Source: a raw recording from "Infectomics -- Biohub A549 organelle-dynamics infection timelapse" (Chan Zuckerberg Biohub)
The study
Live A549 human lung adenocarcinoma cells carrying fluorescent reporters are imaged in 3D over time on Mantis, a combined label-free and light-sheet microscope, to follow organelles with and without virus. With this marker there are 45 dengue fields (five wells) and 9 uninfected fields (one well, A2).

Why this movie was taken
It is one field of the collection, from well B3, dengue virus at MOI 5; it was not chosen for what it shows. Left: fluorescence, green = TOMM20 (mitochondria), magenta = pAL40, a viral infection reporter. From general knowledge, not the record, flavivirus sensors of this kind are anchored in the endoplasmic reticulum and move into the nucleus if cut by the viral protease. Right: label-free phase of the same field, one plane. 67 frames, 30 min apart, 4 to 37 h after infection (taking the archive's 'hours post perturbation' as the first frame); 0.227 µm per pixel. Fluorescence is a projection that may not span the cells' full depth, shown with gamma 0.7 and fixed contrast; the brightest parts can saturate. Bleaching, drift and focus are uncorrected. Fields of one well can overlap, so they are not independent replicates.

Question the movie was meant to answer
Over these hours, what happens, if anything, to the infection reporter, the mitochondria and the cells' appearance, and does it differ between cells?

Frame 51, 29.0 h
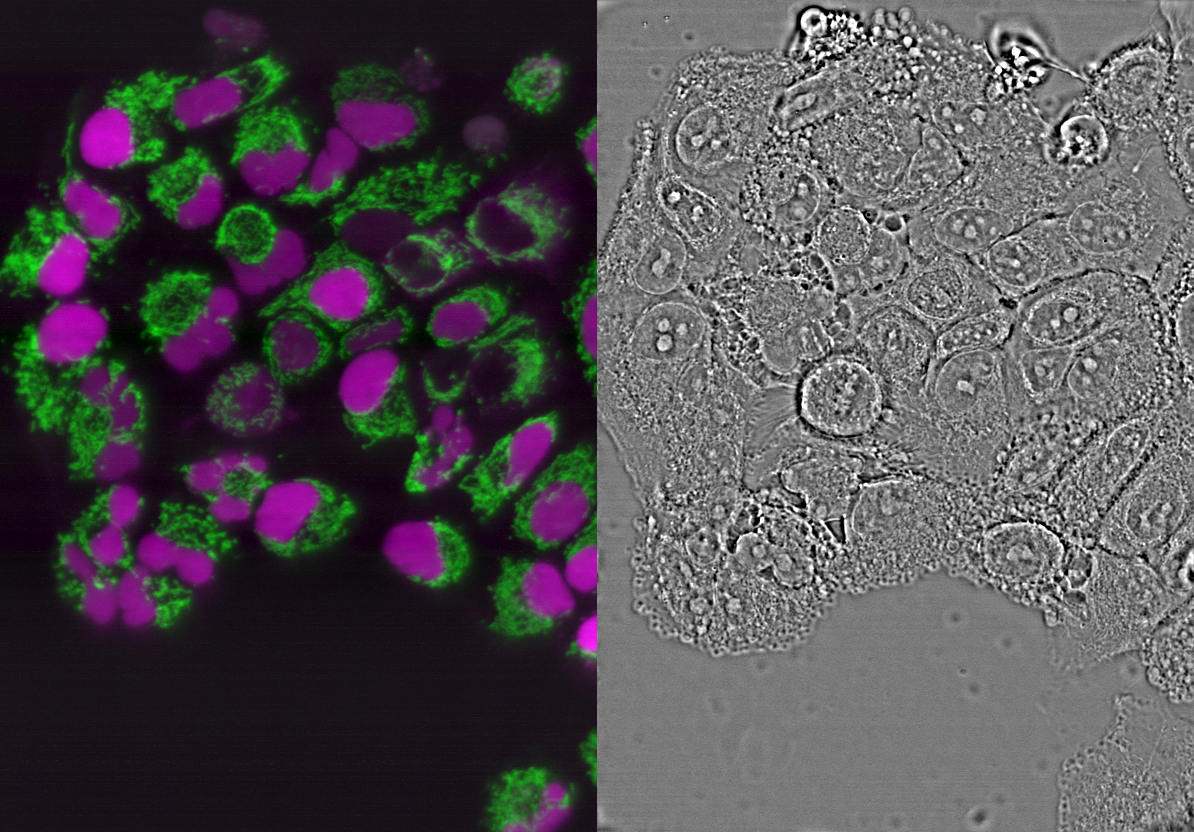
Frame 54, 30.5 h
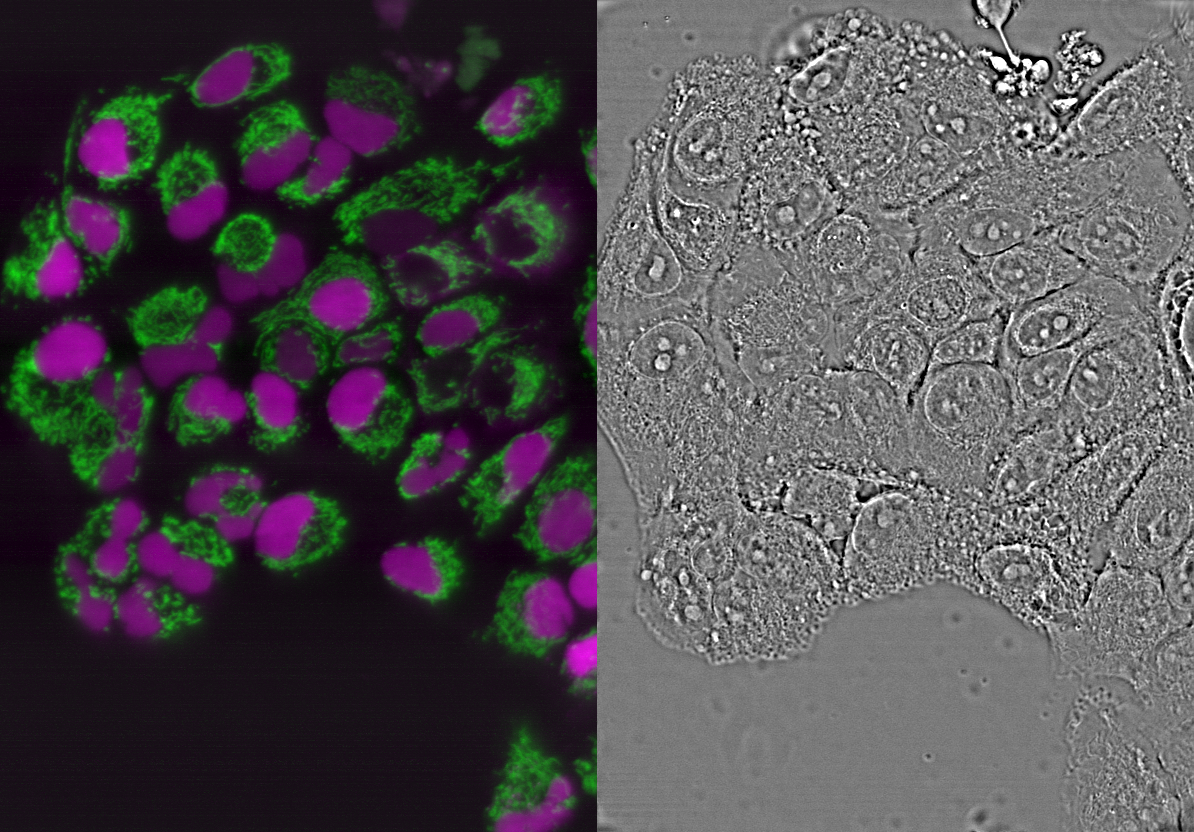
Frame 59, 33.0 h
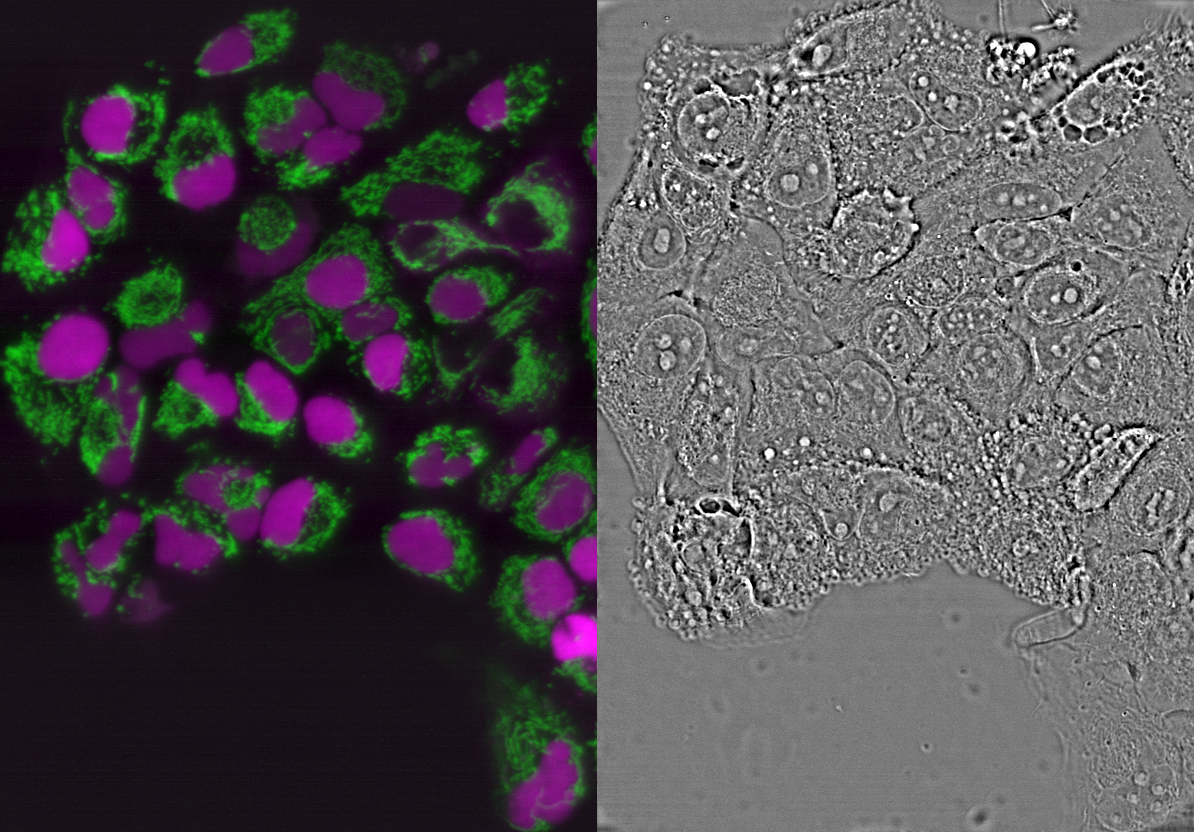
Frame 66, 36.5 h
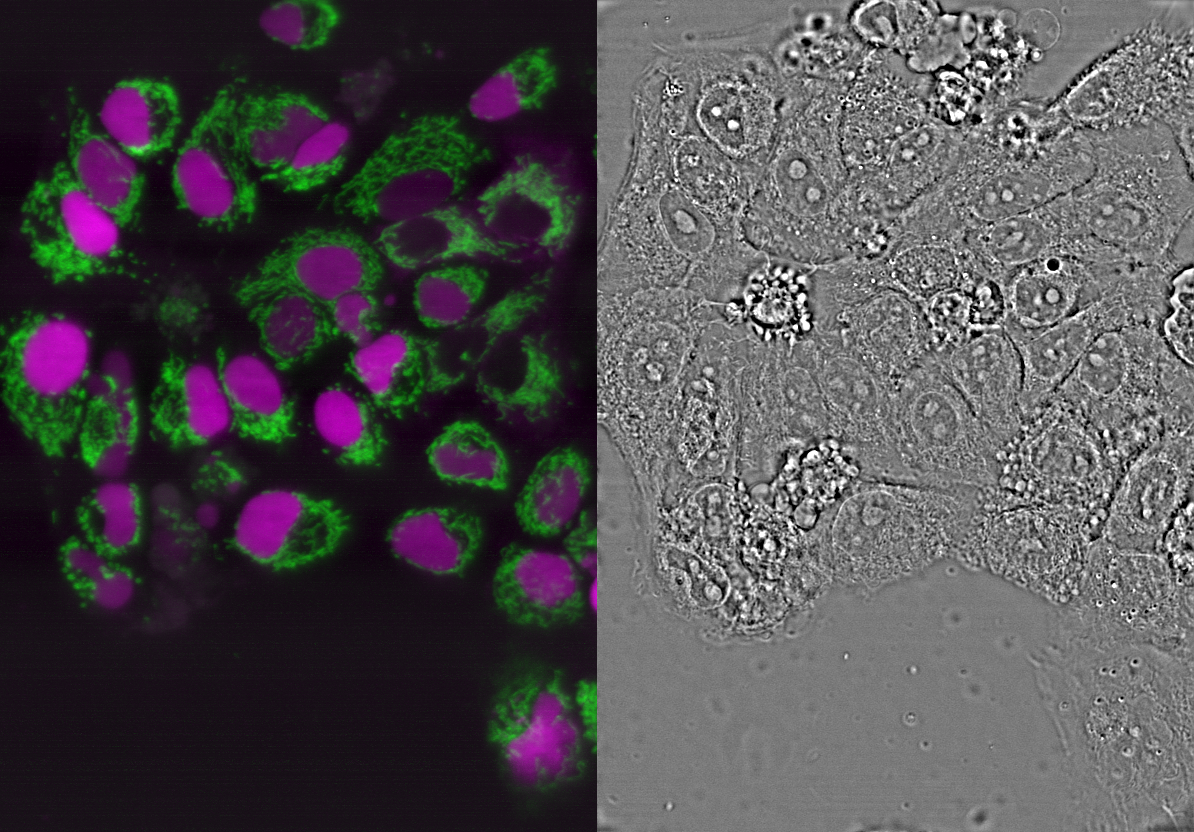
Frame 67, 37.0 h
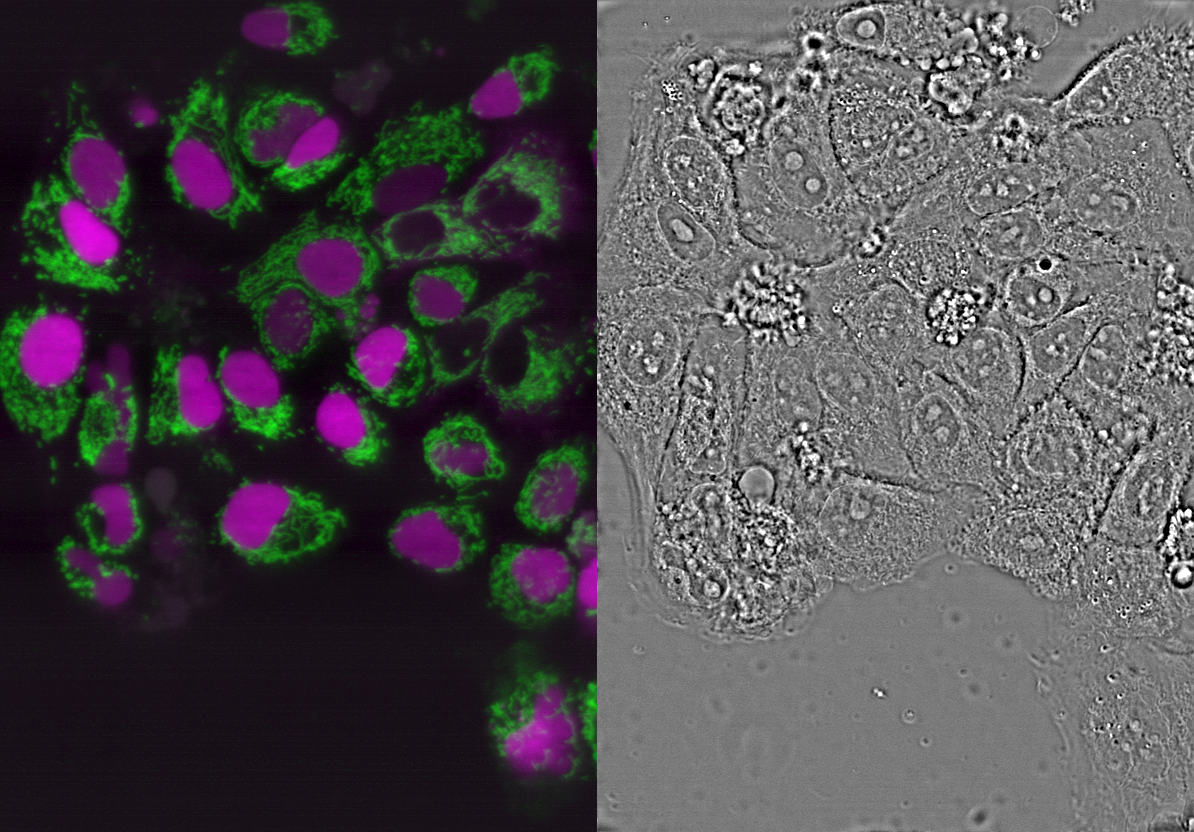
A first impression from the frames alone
Nuclear lobing and mitochondrial compaction reverse as the neighbouring cell dies and space opens. Seen: at 32-33 h this reporter-filled cell has a kidney-shaped nucleus against a compact TOMM20 mass. By 35 h the nucleus is a large smooth oval, TOMM20 runs in long strands, and the cell spreads toward the space left by its dead neighbour. It looks healthy to 37 h. No mitosis is visible in between. Inference: the lobed and compacted state may depend on cell spreading and crowding, acting through cortical tension or centrosome pull. It need not be an irreversible stage of infection. This is direct single-cell evidence that lobed cells can recover, which the summary left open. One cell cannot separate the gain in space from a spontaneous change.

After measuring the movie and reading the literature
Dented nuclei smooth out beside a dying neighbour
In dengue-exposed human lung cells, two dented nuclei, in two of five movies, became larger and smooth within about two hours of the next cell dying; but other nuclei smoothed with no recorded death nearby and several beside a death stayed dented, so whether the death was the trigger is untested.

What the claim lacks comes first. That a neighbour's death causes the nucleus to recover would need a complete list of deaths with time-shifted controls, cell outlines, the 3D stacks and an induced neighbour loss. None of these was done, and the one comparison I ran does not support a general effect.

The event itself is real. For hours the target's reporter-filled nucleus is kidney-shaped, with mitochondria massed in the dent. Between 32.5 and 33.5 h the dent disappears: solidity rises from 0.94 to 0.97 and projected area from about 100 to 132 µm². Mitochondria then line most of the nuclear rim, coverage going from about 0.3 to 0.7-0.8. Their projected area does not grow, so this is redistribution. Phase shows no rounding and no division.

The adjacent cell collapses in the same frames. The two cannot be ordered at 30-min steps. The target's nucleus had begun to enlarge about 3 h earlier, which argues against the death being the whole cause.

One of four other dengue movies shows a clear match: in A4 a lobed nucleus beside a collapsing cell goes from solidity 0.847 to 0.956 in one frame and stays smooth to the end. In B2 a dumbbell nucleus about 25 µm from a death smooths without area gain. Two other B2 nuclei beside deaths stay lobed, and some nuclei smooth with no listed death near. Around 24 hand-chosen deaths, scored recoveries were 3 of 8 indented nuclei near and 3 of 106 far. One of the three was a tracking error, the other two were already known, five did not recover and four of those became more irregular, perhaps through merged outlines. Uninfected cells cannot serve as a control because their nuclei do not fill with reporter.

Seen, then: in two cells the dented state reversed close in time to a neighbour's death. Released space or squeeze as the cause is inference, about 50% likely. Spontaneous change remains, and the projection could produce part of it through rotation or overlying mitochondria, although the phase outline agrees. Cortical tension and centrosome pull are untested. Nothing indicates that infection recedes: the reporter stays in the nucleus.

No paper accompanies the record. Folded nuclei are known to smooth as cells spread (PMC10308086). When poorly spread endothelial cells detach under flow, survivors fill the gaps and wrinkled nuclei become rarer (PMC12910434). What is left as new is two reporter-positive, dengue-exposed cells doing this beside a death: a new case of a known behaviour.

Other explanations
1. Spontaneous shape change or the cell's own movement, timing coincidental (about 30%). For: the same nucleus changed shape and place earlier (partly hidden under mitochondria around frames 35-38); area began to rise near frame 53; smoothing without a listed death exists. Against: abrupt change within about one frame of a death in two wells.
2. Nuclear rotation or change in imaged depth (about 12%, perhaps a contributor). For: area rose about 50% at similar reporter level; a projection cannot exclude a hidden dent. Against: phase outline changes in step and smoothness lasts 3.5 h. Needs the z-stack.
3. The living cell, by spreading, displaces or triggers the death of its neighbour (about 5%). Area rising before the death fits; order is unresolved at 30 min.
4. Segmentation artefact: excluded for the target by viewing contours, but it affected other automatic hits.
5. Mitosis: excluded by phase and unbroken frames.
Cortical tension, centrosome pull and reversal of infection are untested.

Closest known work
Nearest, PMC12910434 (opened in passages): endothelial monolayers under flow; poorly spread cells detach, retained cells fill the gaps and gain cell area; wrinkled tall nuclei become rarer; its introduction states that wrinkles smooth as the cell spreads. Same: loss of neighbours, spreading of survivors, link of nuclear smoothness to spreading. Differs: shear-induced detachment, wrinkles rather than one deep dent, no virus, no mitochondria. Left as new: two reporter-positive dengue-exposed cells doing this beside a death, with mitochondrial redistribution measured in one.
PMC10308086 (opened in passages): nuclear shape set by excess lamina area; folds in rounded or partly spread cells smooth on spreading. Same principle; a geometric model compared with cell images; no cell death in the passages read.
PMC13650492 (abstract opening only): nuclear wrinkle frequency rises with cell density. Same crowding link; no death or infection in the part seen.
PMC8534263 (abstract opening only): irregular, lobed nuclei in isolated MDCK cells and those lacking tight junctions, so contact loss can act in the opposite direction.
PMC9640912 (abstract opening only): live dengue protease-dependent reporter for ER remodelling; nuclear recovery not mentioned in the part seen.

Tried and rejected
The first nuclear tracker split the target nucleus and missed the known event; the corrected one finds it, though many other hits are merged or touching nuclei. An automatic death finder was too permissive; deaths were then chosen by eye from its candidates and timed, so the list of 24 is incomplete and 'no death nearby' means none in that list. The near/far comparison is not used as proof: of 3 near recoveries 1 is a track switch and 2 were known beforehand; mean solidity change ran against the claim. A4 nucleus at (235,200) smooths at frames 46-48, 129 px from the frame-45 death; left as ambiguous. B4 and A3 gave no clear case. A time-shifted control and cell-area outlines were not run; almost no calls remained.

